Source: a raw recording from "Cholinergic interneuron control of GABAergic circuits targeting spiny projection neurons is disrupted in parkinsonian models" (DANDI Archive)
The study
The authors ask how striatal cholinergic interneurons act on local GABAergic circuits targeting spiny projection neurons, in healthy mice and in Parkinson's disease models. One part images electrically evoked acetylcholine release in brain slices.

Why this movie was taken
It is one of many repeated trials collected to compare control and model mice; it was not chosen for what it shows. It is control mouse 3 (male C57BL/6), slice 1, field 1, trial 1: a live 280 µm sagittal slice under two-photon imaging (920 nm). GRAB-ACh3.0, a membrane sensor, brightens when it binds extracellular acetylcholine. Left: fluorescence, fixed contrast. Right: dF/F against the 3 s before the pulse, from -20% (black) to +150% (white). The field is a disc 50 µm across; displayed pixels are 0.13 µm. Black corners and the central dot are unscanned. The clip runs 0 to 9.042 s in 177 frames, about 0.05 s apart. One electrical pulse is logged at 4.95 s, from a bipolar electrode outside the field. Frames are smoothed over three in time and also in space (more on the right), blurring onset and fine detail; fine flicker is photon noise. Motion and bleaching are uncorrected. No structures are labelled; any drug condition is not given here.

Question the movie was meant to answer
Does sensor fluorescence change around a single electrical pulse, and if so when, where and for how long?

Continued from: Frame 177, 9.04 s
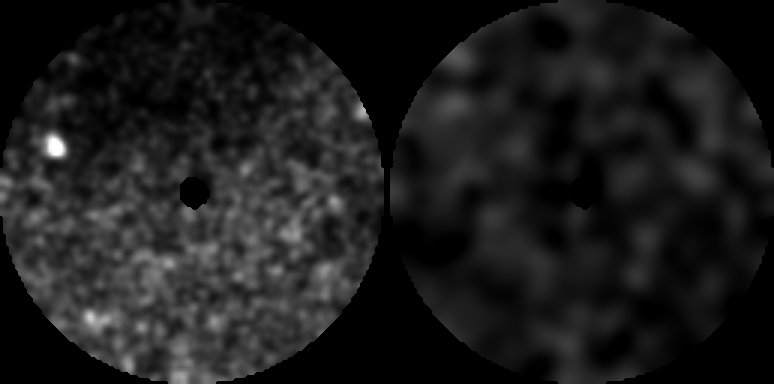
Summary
Cholinergic interneurons spread acetylcholine through the striatal neuropil from dense axons, and acetylcholinesterase removes it. From 0 to about 4.83 s, GRAB-ACh3.0 showed no large synchronous release, only a slow fall from about 7% above the pre-pulse baseline that is probably bleaching; steady tonic release would be invisible. A faint broad rise at 4.88 s is best explained by frame averaging across the pulse at 4.95 s. The sensor then brightened nearly everywhere in the sensor-rich neuropil, reaching roughly 50-85% above baseline (mean about 70%) at 4.98-5.03 s, as expected if many terminals released almost together. It fell to about 50-65% at 5.09 s, 30-40% at 5.19 s and 5-15% at 5.39 s, and was lost in flicker by about 5.55 s. Acetylcholinesterase and diffusion probably ended the signal, with sensor unbinding shaping its decay. The tissue also shifted by about 0.2 µm with the pulse and slid back over about a second. No second release or rebound was visible through 9.04 s; the resting signal ended about 5% below baseline, again probably from bleaching. Axons may have been excited directly, or interneurons recruited through glutamatergic inputs.

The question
Yes: the sensor brightened once around the pulse, and the movie answers this clearly for this trial. Frames at 4.93-5.03 s show the rise and peak, 5.09-5.39 s the decay, and 5.55 s the near-complete return. The signal lasted about 0.5-0.6 s, spanning the sensor-rich neuropil; a rounded area to the side and the sensor-poor sector responded weakly. The small tissue shift does not explain it: the shift persisted after the signal had gone, and the unresponsive bright spot moved without brightening. The answer is only partial for exact latency, because averaging places apparent signal before the pulse, and for fine location, because of smoothing, noise and the shift. The sensor does not show directly how long free acetylcholine lasted. One control trial cannot address the model mice, nor the mechanism of release.

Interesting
1. Thin processes near the centre are faint at rest, stand out strongly at 4.93-5.09 s, and return to their resting contrast by about 5.6 s, while the tissue is still displaced. They may be neurites rich in sensor or close to release sites. Moderate confidence that they are neurites, low for the cause; a focus shift could contribute. Test: average aligned trials and add a structural label.

2. A rounded area to the side, roughly 10 µm across, responds weakly and is near baseline by 5.14 s. It holds a dim core bordered by bright points, some of which fall below baseline while the tissue is displaced. It could be a cell body excluding sensor, with autofluorescent granules, rather than a place without acetylcholine; movement exaggerates it. Low to moderate confidence. Test: take a z-stack with a cell marker, and puff on acetylcholine.

3. The signal decays with a time constant of about 0.2 s, halving in about 0.1-0.15 s. Four other control recordings decay similarly, at about 0.2-0.27 s, so the fast fall is fairly certain, but how clearance and sensor unbinding share it is not. In striatal slices an acetylcholinesterase-inhibiting drug prolongs this sensor's signal (PMC13449880). Test: block acetylcholinesterase here, and measure sensor unbinding at the same temperature.

4. The pulse-locked tissue shift of about 0.2 µm begins with the response and outlasts it. Other control recordings show similar shifts of roughly 0.05-0.35 µm. High confidence that it is real; its cause, whether mechanical, electrical or cell swelling, is unknown. Test: pulse with release blocked and track a non-responsive marker.

